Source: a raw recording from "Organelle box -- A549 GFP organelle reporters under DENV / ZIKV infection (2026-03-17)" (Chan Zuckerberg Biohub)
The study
Live human A549 lung adenocarcinoma cells, each well carrying one GFP-tagged organelle marker, were imaged in 3D on a spinning-disk confocal every 6 h under Dengue virus infection, Zika virus infection or no infection (two replicate wells).

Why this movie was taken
It is one uninfected control field, well A5, among many fields collected to compare organelle markers with and without virus; it was not chosen for what it shows. Left panel, grey: GFP-tagged G3BP1, a stress granule marker, as a maximum projection that may not span the cells' whole depth, shown with gamma 0.7 and fixed contrast; the brightest parts can saturate. Right panel, grey: label-free phase of the same field, one plane, reconstructed from brightfield. No virus was added to this well. Scale 0.353 µm per pixel. There are only 5 frames, at 0, 6, 12, 18 and 24 h after the first frame, so cells can move, divide or detach unseen between frames. Bleaching, drift and focus were not corrected. Fields of one well may overlap and are not independent replicates.

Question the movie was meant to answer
Without virus, how is G3BP1 distributed in these cells, and do its distribution or brightness, or the cells' number, shape and position, change over 24 h?

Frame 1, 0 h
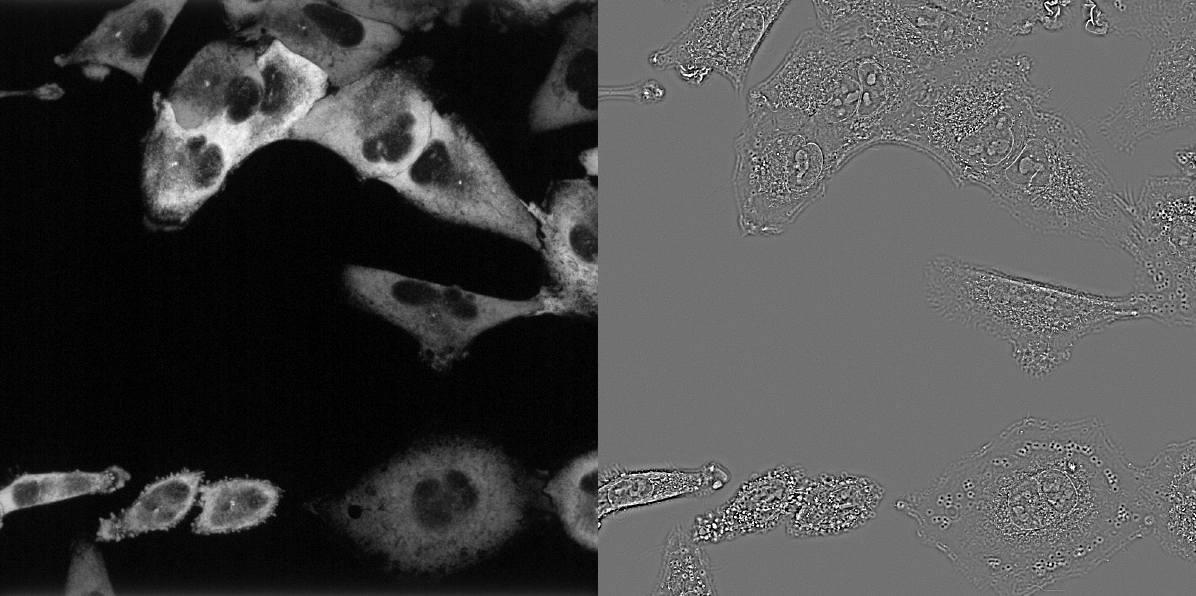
G3BP1 is spread through the cytoplasm of these A549 cells and largely kept out of their nuclei, as expected of cells that are translating normally. In other work, this RNA-binding protein stays dispersed while ribosomes occupy most mRNA. When stress stalls initiation, often through eIF2α phosphorylation, the released mRNA lets G3BP1 condense with it into stress granules. Dengue and Zika viruses are known to interfere with that response, so this virus-free well shows what the marker and the cells do over 24 h of culture and imaging alone.

At the start, no cell carries the many large cytoplasmic granules of a full stress response. Several have just one or two small bright spots near the nucleus; these could be tiny G3BP1 assemblies or tagged protein gathered at another structure, perhaps the centrosome, and this marker alone cannot tell. Signal differs between neighbours, probably through both expression level and cell thickness.

The cells leave much of the substrate bare, so they have room to spread and migrate. Some are joined in an arched group, with several indented or lobed nuclei. A broad, thin cell holds vesicles or droplets near its margin, while beside it two small, compact cells with spiky edges lie together, possibly recent daughters, though no division was seen.

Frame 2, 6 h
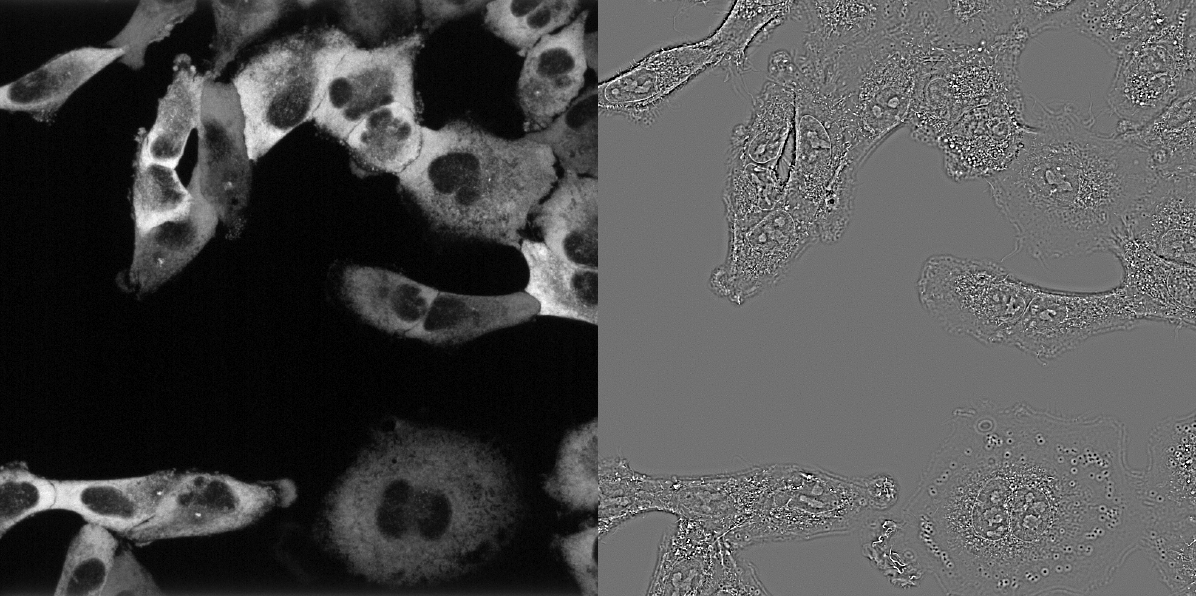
Cells are already filling the field while G3BP1 remains dispersed in their cytoplasm, so six hours of culture, movement and changing shape have not brought on a visible stress granule response. Roughly 27 cells now show in the field against 16 at the start, and bare substrate has fallen from about half to under 40%; a rise this fast probably includes cells crawling in as well as division. Isolated bright spots persist in several cells, but none has gained a field of large granules.

The arched group has loosened and regrouped: a slit has opened between cells at one end, and a compact cell with a lobed nucleus now bulges among its neighbours. This probably reflects actin-driven crawling and remodelling of cell contacts, although six-hour gaps make individual identities uncertain.

Below the arch, one apparently continuous cytoplasm held two nuclear profiles at 0 h; now a seam separates two cells, each with its own nucleus. Division is possible, but so is a boundary that was hidden before. The spiky compact pair has given way to smoother, elongated cells in a chain, consistent with respreading after division but not proof of it. The broad cell stays put, rounder, with two nuclei or lobes.

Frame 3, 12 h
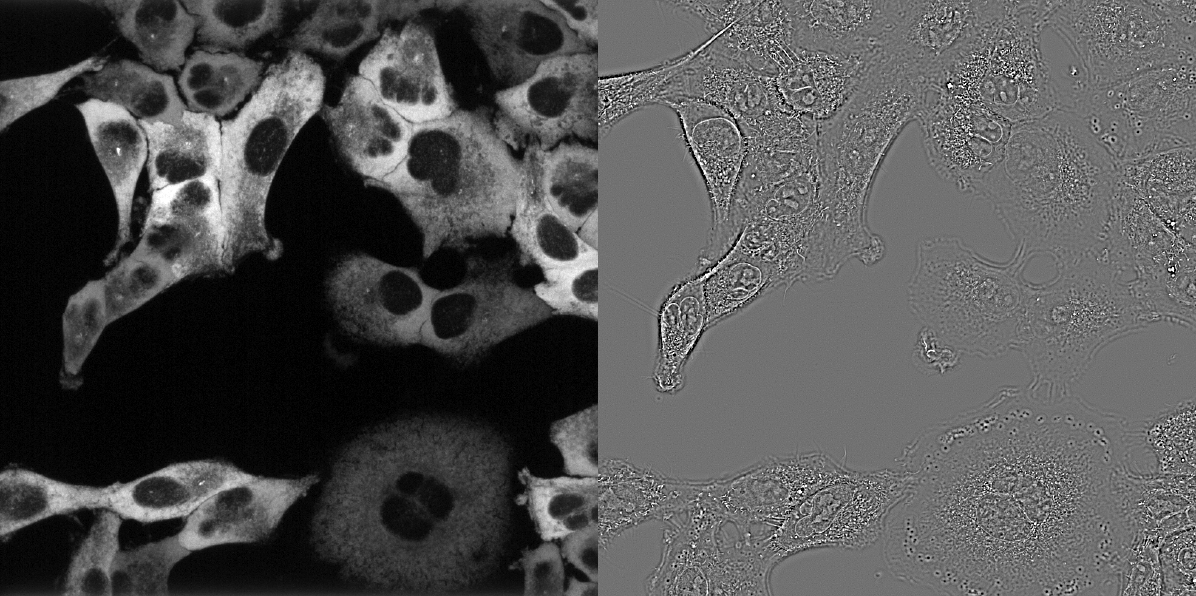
The cells keep crawling and spreading while G3BP1 stays dispersed, so a half day of culture has still not brought on a visible stress granule response. The sheet has gained a few more cells and bare substrate is down to about a quarter of the field. A wedge of that substrate now reaches up between the two arms of the arch, although phase shows thin, G3BP1-poor cell sheet still joining them at the top. The cells of one arm form a column trailing into a narrow chain, flanked by a teardrop-shaped cell with a thin tail. Contacts have probably yielded to traction from cells moving apart, although some may have entered or divided unseen.

The pair below the arch has spread, its nuclei now rounder and smoother; the persisting seam supports two separate cells. The broad cell still holds its marginal droplets and clustered nuclear lobes, but its G3BP1 signal is dimmer. Its visible area has grown by about a fifth since 6 h while its summed signal barely changed, so the same protein is probably spread through a wider, thinner cell rather than bleached or lost; a focus change is also possible.

Several small spots lie in a G3BP1-poor zone beside or between nuclear lobes, probably where organelles crowd out cytosol, which favours a centrosome or Golgi region without proving it.

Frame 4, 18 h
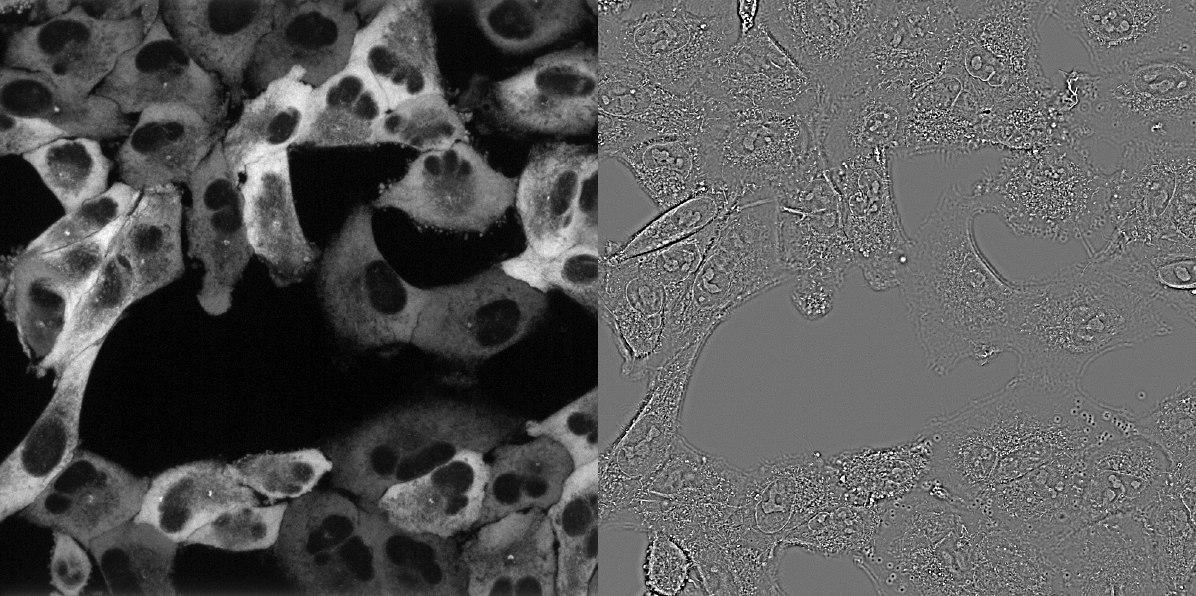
The cells have closed up much of the bare substrate while G3BP1 stays dispersed, so increased crowding and contact have not triggered a visible stress granule response. The column and chain have given way to a compact cluster, and a long, thin cell now bridges it to the cells below. More cells occupy the field, about 43 against 33 at 12 h, through immigration, unseen division or both. A nearby cell pushes a blunt lobe into the gap, perhaps a protrusion or a tail being withdrawn.

The pair below the arch remains joined at its seam although its nuclei have moved from about 20 to about 40 µm apart, so this contact has held as both cells spread.

The broad, dim cell no longer stands as one. Dim cells with two or more nuclear profiles now lie on both sides of its old centre, with similar droplets near the old margin in more than one place, and a much brighter cell sits between them. Division of the broad cell into dim, multinucleate daughters would explain this well, with the bright cell moving in; but it could also have retracted while dim neighbours entered, since no mitosis was caught. Single spots beside nuclei persist without multiplying, more like a stable perinuclear structure than growing granules.

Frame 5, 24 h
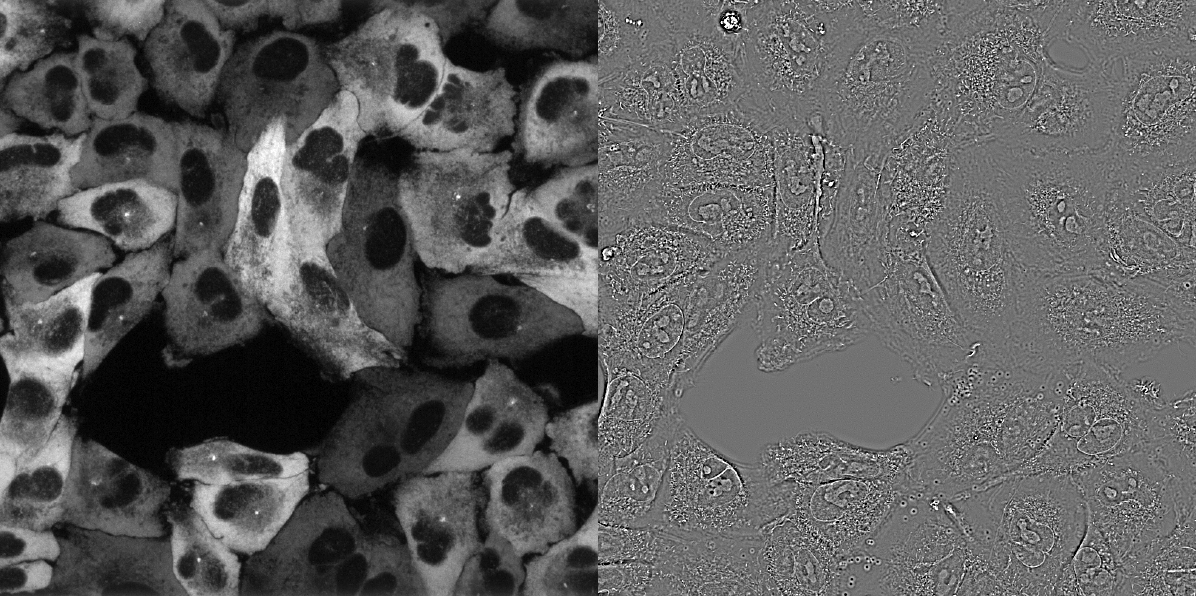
The cells have nearly closed the sheet, mainly by crawling and spreading, leaving one sizeable, enclosed patch of bare substrate. Bare area fell from about 15% to 6% of the field while the number of cells in view hardly changed, so this last step needed little net gain of cells. The cell with a lobed nucleus has flattened against its neighbours, and the space around it is mostly filled. A broad cell now stands where the blunt lobe projected, which favours an advancing protrusion over a withdrawn tail, if it is the same cell.

The bodies of the long-lasting pair have been drawn apart: one cell is now tall and narrow, and a ragged G3BP1-poor strip replaces the tight seam. Phase shows cell texture across that strip rather than bare substrate, so thin lamellae probably still touch or overlap there, and lasting separation is not shown. Bright cells with streaked cytoplasm extend beside them toward the lower sheet. The dim, multinucleate cells that took the broad cell's place persist, still with droplets.

G3BP1 is still cytoplasmic and dispersed, with no consistent change in brightness. The spots stay few per cell and perinuclear as cells reshape, fitting a centrosome-associated site without proving it. In this field, 24 h of virus-free culture and imaging produced no visible stress granule response at the sampled times; brief granules could have been missed.

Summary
G3BP1 is an RNA-binding protein that, in other work, stays dispersed during normal translation and condenses with released mRNA when stress stalls initiation. Here it remained cytoplasmic, dispersed and largely excluded from nuclei at every sampled time, with only a few isolated spots.

The cells, meanwhile, filled the field at every interval. Bare substrate fell from about 49% to 39, 27, 15 and 6%, as cells in view rose from about 16 to 27, 33, 43 and 44. At 0 h they formed an arch and scattered groups. By 6 h the arch had opened and regrouped, and by 12 h a wedge of bare substrate divided its arms below a joined top. By 18 h cells had closed in around the gap, and by 24 h one sizeable patch and small gaps remained. Crawling and spreading probably drove this, with division, immigration or both adding cells until 18 h; the last closure needed almost no net gain.

The pair with a lasting seam was drawn apart between 12 and 24 h. Phase shows cell texture across the G3BP1-poor strip between them, so thin lamellae probably still connect or overlap there.

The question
Answered for this field at these times. All five frames show dispersed cytoplasmic G3BP1 without fields of large granules. The same reporter does show granules elsewhere: many cells in a Zika-infected well carry them by 18 and 24 h, so a comparable response here would have been visible. Granules that formed and dissolved between frames could have been missed, and one cell in another field of this same virus-free well held many bright foci at 12 h, so occasional cells form them without virus.

Brightness differs strongly between cells, but the mean over the cell-covered area stays within about 8% across the frames. The field's total G3BP1 signal more than doubles because more cells cover it. Changes in cell thickness, focus and membership of the field still prevent a firm reading of protein level per cell.

Cell number, shape and position clearly change. The count rises about 2.7-fold, more than one doubling, so unless the cells cycle unusually fast some probably crawled in. Counts at the field edge are approximate, no mitosis was caught, and one field cannot represent the well.

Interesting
1. Single bright G3BP1 spots lie beside nuclei in many cells throughout, in a zone otherwise poor in G3BP1. They could mark a centrosome-associated pool, a small condensate or an aggregate of tagged protein. I am confident they recur but unsure of their identity. Staining for pericentrin and poly(A) RNA, with cycloheximide treatment and untagged cells stained for endogenous G3BP1, would help.

2. Many nuclei appear lobed or multiple, here and in the other fields, infected or not. The broad cell shows two main profiles at 0 and 6 h and at least three at 12 h. This could reflect nuclear deformation, failed cytokinesis or rotation of an already lobed nucleus. I am fairly sure of the lobing but not its cause. A DNA dye and lamin marker, imaged in 3D every few minutes, would distinguish these.

3. The broad cell spreads while its G3BP1 dims, with little change in summed signal from 6 to 12 h, which fits thinning. At 18 h dim, multinucleate cells with similar droplets occupy its place. If they are its daughters, it was a polyploid cell still able to divide rather than a senescent one; A549 giant cells induced by a drug can resume proliferation when it is removed [PMC6199859]. Overlap or replacement by neighbours remains possible. Imaging every few minutes with a DNA dye would decide.

